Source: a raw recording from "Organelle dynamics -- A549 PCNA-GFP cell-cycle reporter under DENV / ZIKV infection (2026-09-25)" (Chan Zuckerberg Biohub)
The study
Live human lung adenocarcinoma A549 cells, endogenously tagged with PCNA-GFP, were left uninfected or infected with dengue or Zika virus at MOI 5 (70,000 cells seeded per well) and imaged in 3D on the mantis label-free and light-sheet microscope. The collection pairs label-free images with a cell-cycle reporter under infection; 33 fields were filmed per condition.

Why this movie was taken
It is one field of the uninfected control, well C2; it was not chosen for what it shows and may be uneventful. Left: fluorescence, white = PCNA, a DNA replication protein whose foci report S phase. Right: label-free phase of the same field, one plane. There are 91 frames, 30 min apart, from 3 to 48 h after the other wells were infected; no clock is printed. Scale 0.227 µm per pixel. The fluorescence is a projection that may not span the cells' whole depth, reduced in size, shown at gamma 0.55 with fixed contrast; the brightest parts can saturate. Bleaching, drift and focus are uncorrected. No channel reports infection, and fields of one well may overlap, so they are not independent replicates.

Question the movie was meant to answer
How do the PCNA signal, its pattern in the cells, and cell behaviour change, if at all, over about two days without virus?

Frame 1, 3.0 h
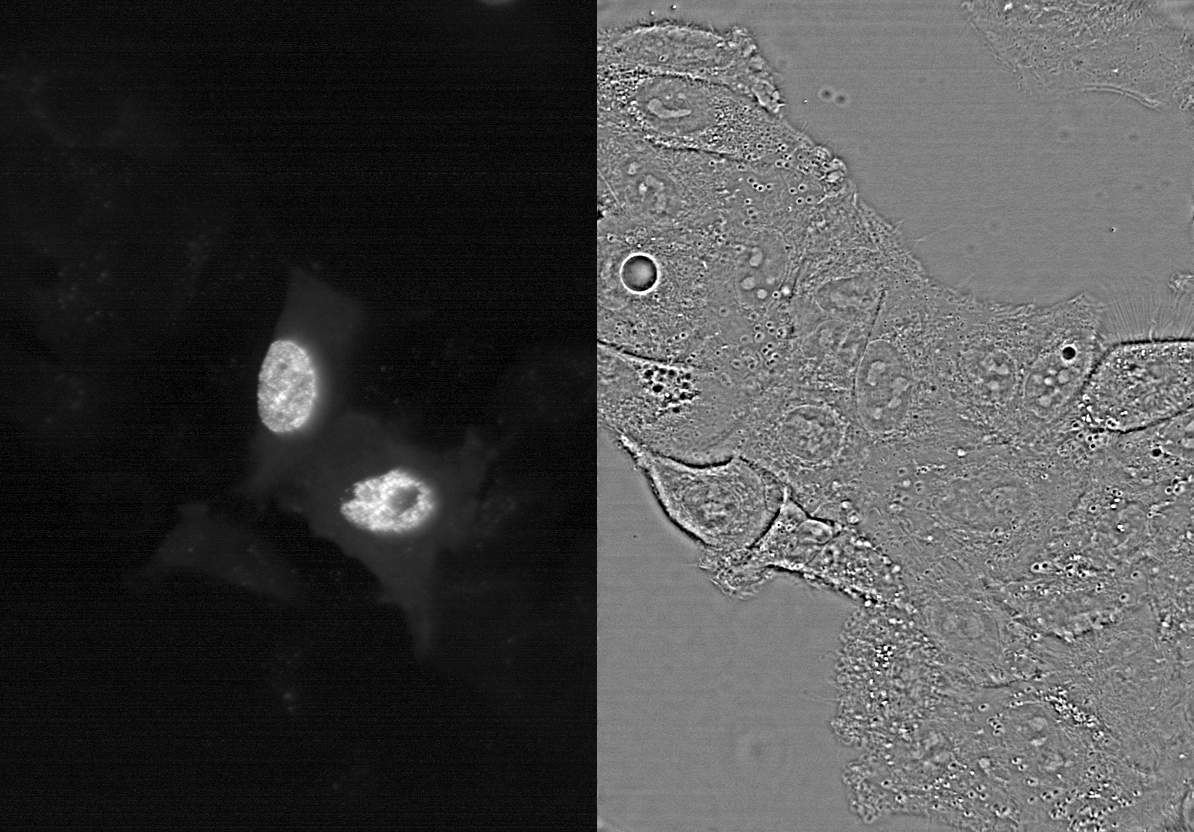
These A549 cells form an epithelial island with free edges, a sheet of carcinoma cells that should keep growing, dividing and moving into the bare space. PCNA is the sliding clamp that encircles DNA and holds polymerases on it. In other cells it is diffuse in the nucleus in G1 and G2, gathers into foci at active replication sites in S phase, and spreads through the cell when the nuclear envelope breaks down at mitosis. Foci typically progress from many and fine in early S to perinuclear and perinucleolar, then few and large in late S. This uninfected well shows how that cycle runs without virus.

Now the island is mostly flat and interphase, with intact nuclei, prominent nucleoli and many cytoplasmic droplets or vesicles. One cell at the right pulls away from open ground, leaving probable retraction fibres. Only two nuclei carry strong PCNA signal, though many more are visible in phase; probably few cells carry the tag, so dark nuclei cannot be read as non-replicating. Both bright nuclei look granular, consistent with S phase: the upper is finely textured, perhaps early S, while the lower has coarser clumps around a dark, probably nucleolar, hole. Saturation and projection make this staging tentative. Both cells also hold a faint cytoplasmic pool.

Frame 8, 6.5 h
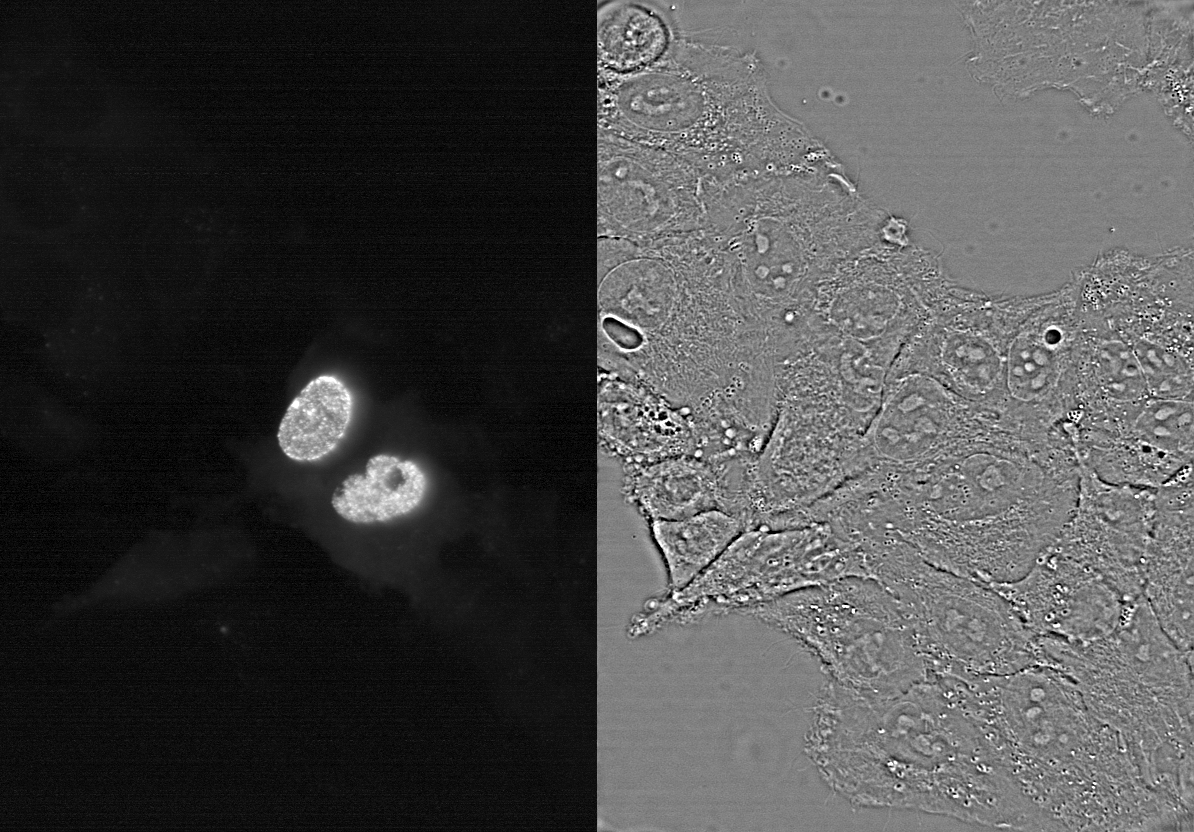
The upper PCNA-bright cell is advancing through S phase, which strengthens the early-S reading. Its fine nuclear texture sharpens into discrete foci by about 5 h, then a bright peripheral rim by 6.5 h. That fits the clamp moving to replication forks in late-replicating chromatin at the nuclear envelope, so this is probably mid-S. The lower nucleus stays granular around its nucleolar hole but is indented and somewhat less clumped; its stage remains uncertain, and the notch may come from mechanical deformation.

On the island's lower edge, the angular cell beside the spindle-shaped one appears to have divided between 4 and 5 h: two small round cells replace it, then flatten as they regain adhesion. These cells carry no clear PCNA signal, so phase alone reports the division. A cell at the upper edge has just rounded, possibly entering mitosis. The retracting cell on the right gave way to a flat, spread margin, so that retraction was transient. Uninfected cells are therefore replicating, and probably dividing, while edges remodel.

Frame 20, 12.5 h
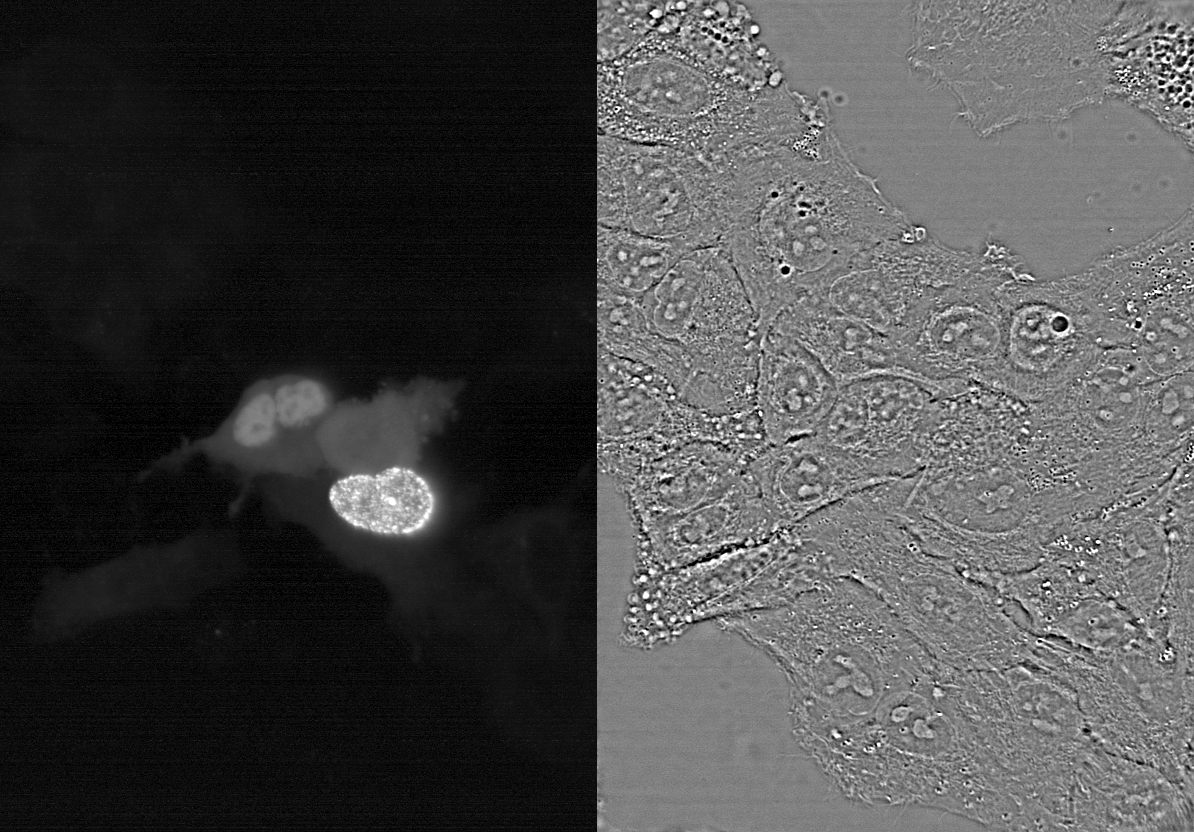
The upper PCNA-bright cell finishes replication and divides, confirming its S-phase staging. Its rim gives way to fewer, larger foci by 8.5 h, as expected when the last heterochromatin replicates. By 9.5 h PCNA is almost wholly diffuse around dark nucleoli, so nearly all clamps have unloaded and the cell is entering G2. At 11 h the cell has contracted off its surroundings on retraction fibres and PCNA fills it evenly, so the nuclear envelope has broken down; G2 was short, at most about 2 h. By 11.5 h it has cleaved into two blebbing bodies. By 12 h one body already enriches PCNA in a folded nucleus, which reads as two nuclei at 12.5 h, while its partner shows only diffuse PCNA and no clear nucleus. This suggests faulty chromosome segregation, though a lobed nucleus or one delayed in re-importing PCNA remains possible.

The lower nucleus now shows sharp foci and a peripheral rim, the pattern its neighbour had at 6.5 h. Its earlier clumps therefore probably marked early S, about 6 h behind. Unlabelled neighbours also divide: a round pair appears at 7.5 h, and another cell rounds at 8.5 h and then flattens.

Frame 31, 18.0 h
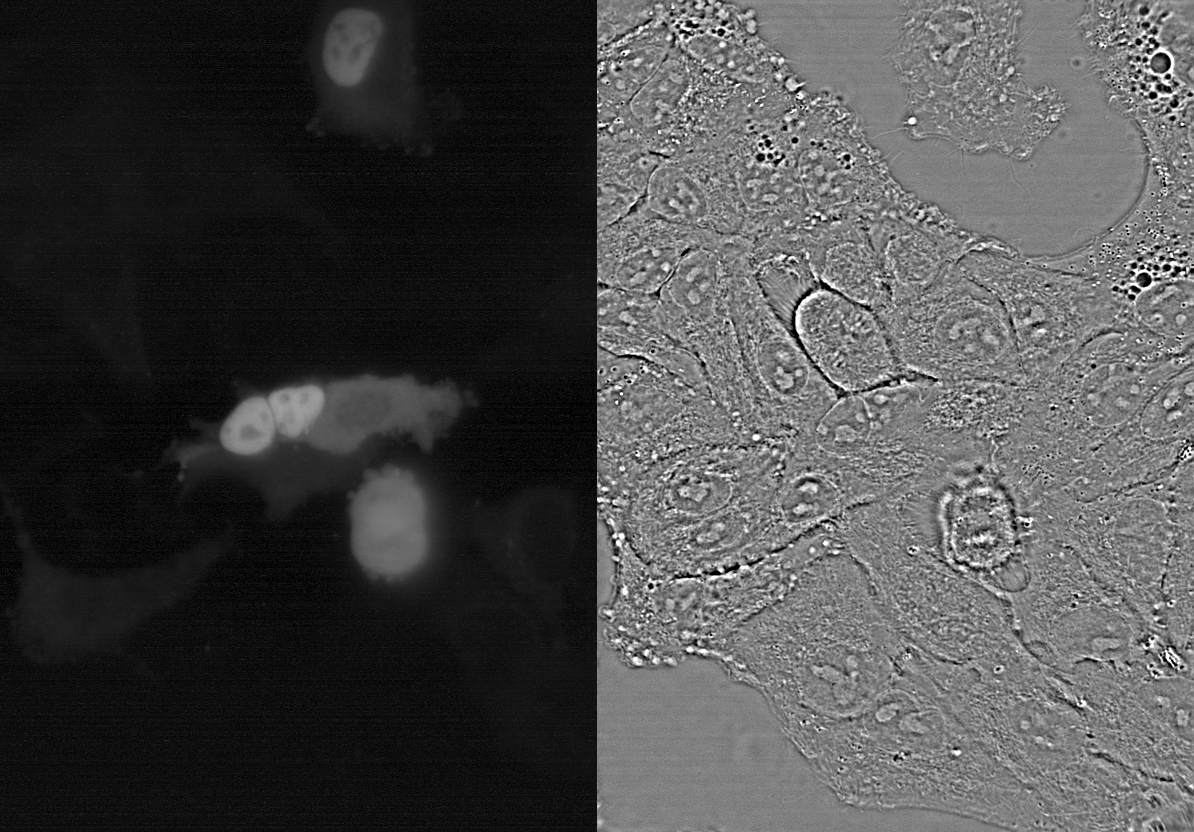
The lower PCNA-bright cell completes S phase and reaches mitosis, repeating its neighbour's sequence about 6.5 to 7 h later. Its many small foci coarsen by 15 h, and at 16 h only a few remain at the nuclear rim and nucleolus, where the last heterochromatin probably replicates. It has been focal since filming began, so its S phase lasted at least 13 h. By 17 h PCNA is diffuse, so the clamps have largely unloaded. At 18 h the cell has rounded, PCNA fills it, and phase shows two bands, probably separating chromosomes in anaphase. G2 again lasted at most about 2 h.

The earlier daughter keeps two distinct nuclei, both regaining PCNA without foci, as in G1. Its partner still lacks a PCNA-positive nucleus 6.5 h after cleavage, making delayed import less likely. Its PCNA-poor oval matches a granular patch without clear nucleoli, so it may be an anucleate fragment, though it still protrudes.

In the upper gap, another tagged cell appears, blebs at 15 h, then spreads as nuclear PCNA rises; it probably divided out of view. An unlabelled cell near the island's centre is now rounding, perhaps entering mitosis.

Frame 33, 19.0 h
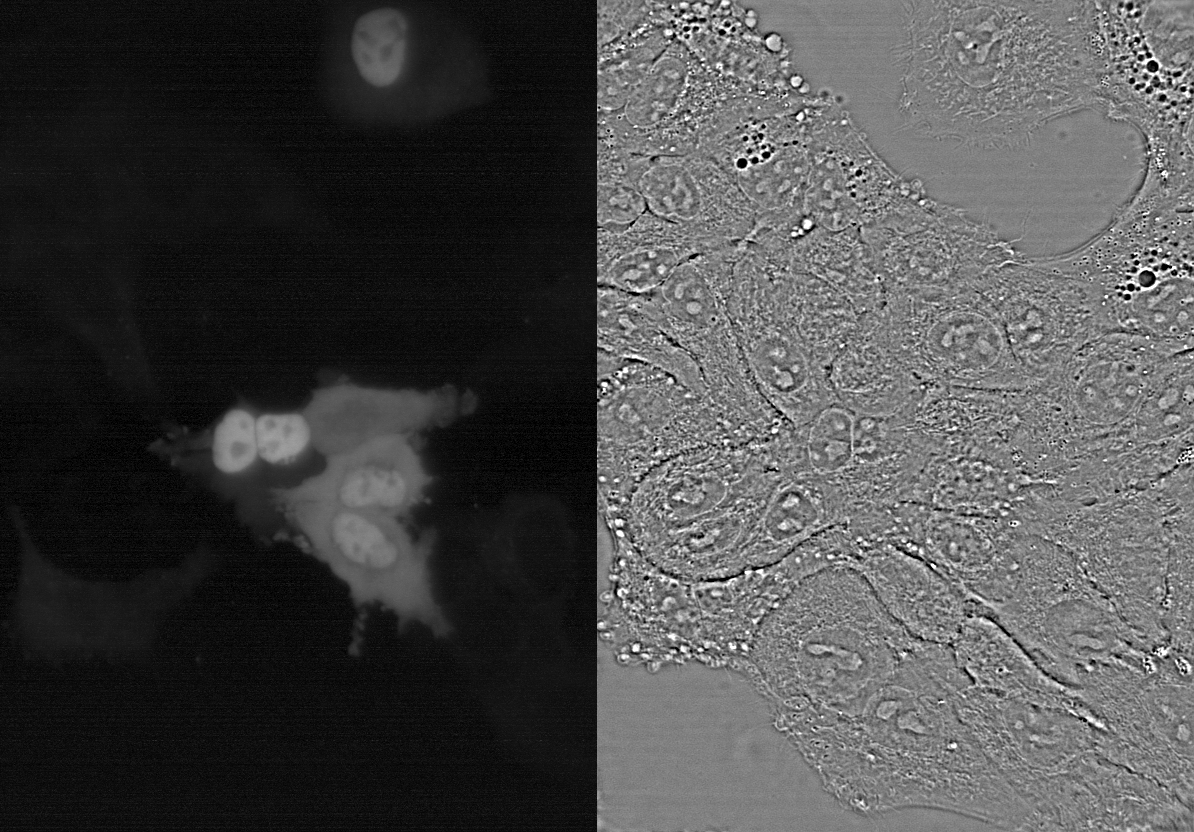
The second PCNA-bright cell completes a regular division, giving each daughter one nucleus. By 18.5 h, 30 min after anaphase, the cell has cleaved in two. The daughters bleb at their margins, as actomyosin-driven cortical contraction would produce, and PCNA is already enriched in compact nuclei, so the envelopes have probably resealed and resumed import. By 19 h the nuclei are larger, with PCNA-poor holes that are probably nucleoli reforming, while the daughters spread; much PCNA remains cytoplasmic, so import is incomplete.

This speed makes delayed import a poor explanation for the earlier division's partner, still without a PCNA-positive nucleus after about 7 h. Its sister's two nuclei, pressed together, stay diffuse as in G1, supporting missegregation.

Two unlabelled divisions accompany this. The central round cell contracts into irregular lobes, then flattens, probably having divided. Below the tagged pair, a cell shows a midline band resembling a metaphase plate at 18.5 h, then two bodies in line by 19 h. In the gap, the tagged cell spreads a broad, thin lamella.

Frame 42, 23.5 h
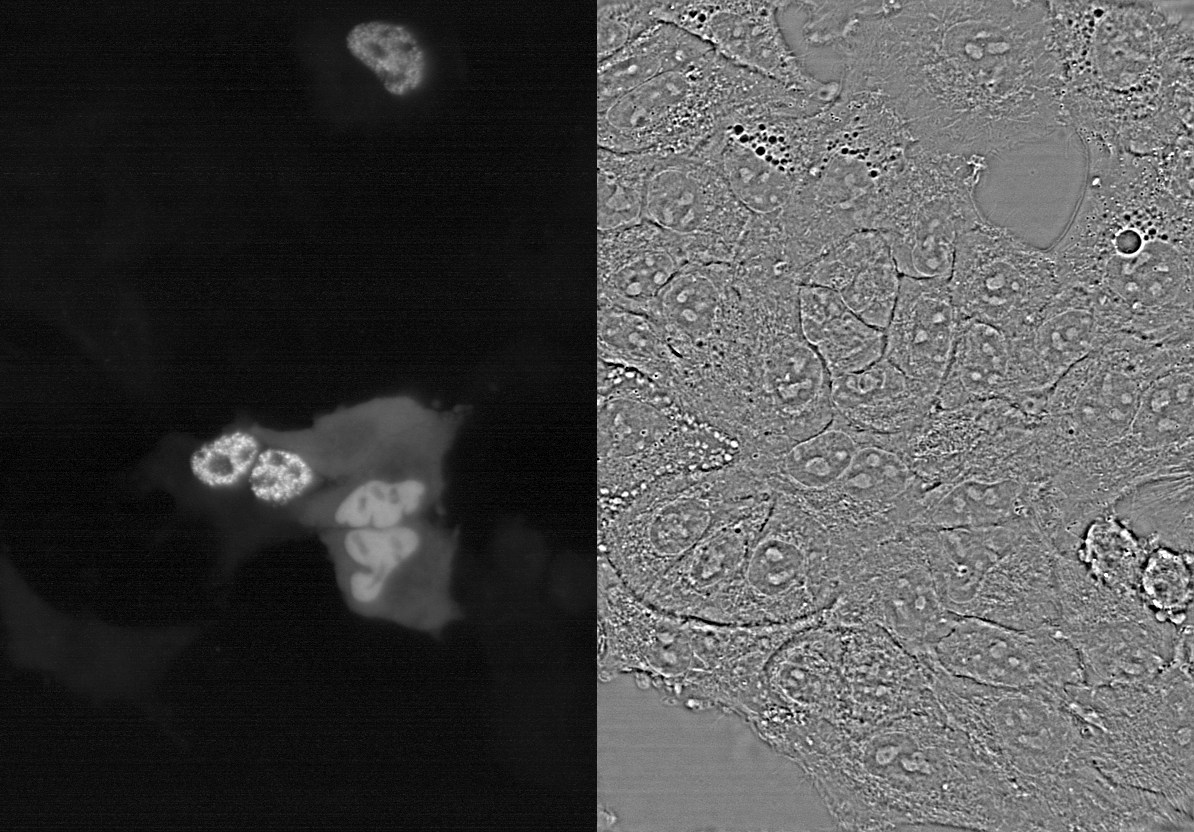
The binucleate daughter has left G1 and started replicating DNA in both nuclei at once. PCNA is diffuse at 21 h, but by 22 h it sits in bright foci in each nucleus, and it stays focal through 23.5 h. G1 therefore lasted about 10 h, and missegregation did not stop S-phase entry. Shared cytoplasmic S-phase activators could synchronise the nuclei, although separate sisters can also match. The gap cell forms foci in the same window, 7 h after its presumed division. A focus shift is unlikely to explain this, because the newer daughters stay diffuse.

Those daughters remain in G1; their nuclei enlarge and become lobed, most deeply in the lower one. The putative anucleate partner still spreads without a PCNA-positive nucleus, consistent with a fragment that cannot replicate.

Unlabelled cells divide near the centre around 20 to 21 h, leaving compact neighbours, and a pair appears at the lower edge by 23 h. On the right, a cell round at 23 h becomes two blebbing bodies by 23.5 h, probably in cytokinesis. Spreading margins meanwhile narrow the upper gap.

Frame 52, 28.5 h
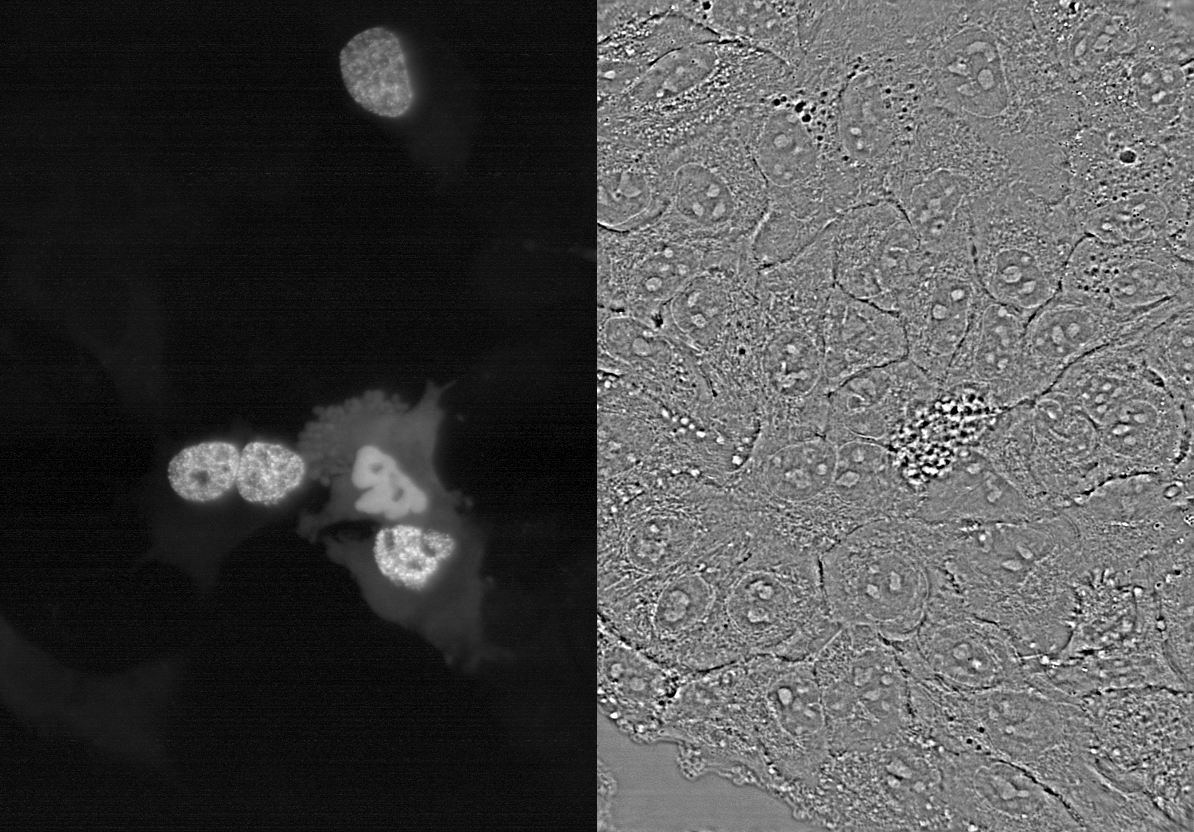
The lower of the two newer daughters leaves G1 and starts replicating. Its PCNA is diffuse at 26 h, speckled at 27 h and in strong foci by 27.5 h, as clamps load at forks. G1 thus lasted about 8 to 9 h, while its sister remains diffuse at 28.5 h, so sisters from one regular division can separate in timing. That makes the binucleate cell's shared entry more suggestive of a common cytoplasm, though still not proof. Both its nuclei enlarge and carry many fine foci, so S phase continues in step. The gap cell also keeps a fine texture.

The putative anucleate fragment bulges toward its binucleate sister at 27 h and by 28.5 h blebs along that side, matching a granular mass in phase. Strong cortical contraction could do this, perhaps as the fragment begins to die, but part of it still protrudes.

Unlabelled cells round or bleb at several sites and then flatten, probably dividing, and spreading neighbours close the upper gap.

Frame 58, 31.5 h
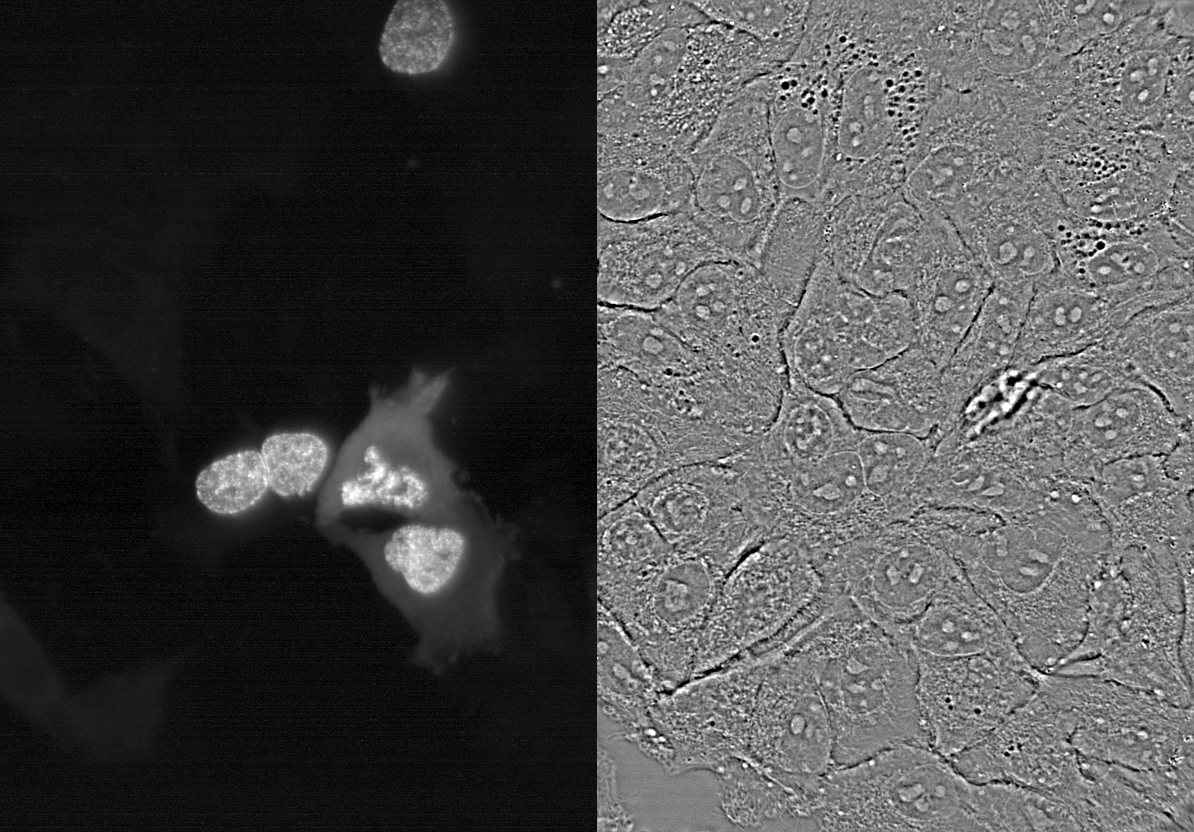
The last newer daughter loses PCNA from its nucleus into its cytoplasm, then starts replicating, about 12 h after its division and 3.5 h after its sister. From 28.5 to 30.5 h its lobed nucleus dims while its cytoplasm brightens, taking nuclear PCNA from roughly three times the cytoplasmic level to about 1.1 times. PCNA has therefore been redistributed rather than destroyed, bleached or defocused. By 31 h the nucleus shows intense, irregular clusters with little diffuse PCNA between them. Clamp loading explains the clusters but not the earlier dimming. A leaky nuclear envelope could release free PCNA and retain bound clamps; reduced import or repair-related loading is also possible, so normal early S is not certain.

The sister's foci become finer and more widespread in a rounder nucleus. Both binucleate-cell nuclei stay focal together, over 9 h into S phase.

Beside them, the blebs withdraw and PCNA-positive particles scatter, while the granular mass collapses into a compact, refractile body by 30.5 h. This supports death of the anucleate fragment, though overlapping cells make its remains hard to assign.

An unlabelled cell cleaves into a round pair by 30 h, which flattens by 31 h; another rounded pair appears lower down at 31 h.

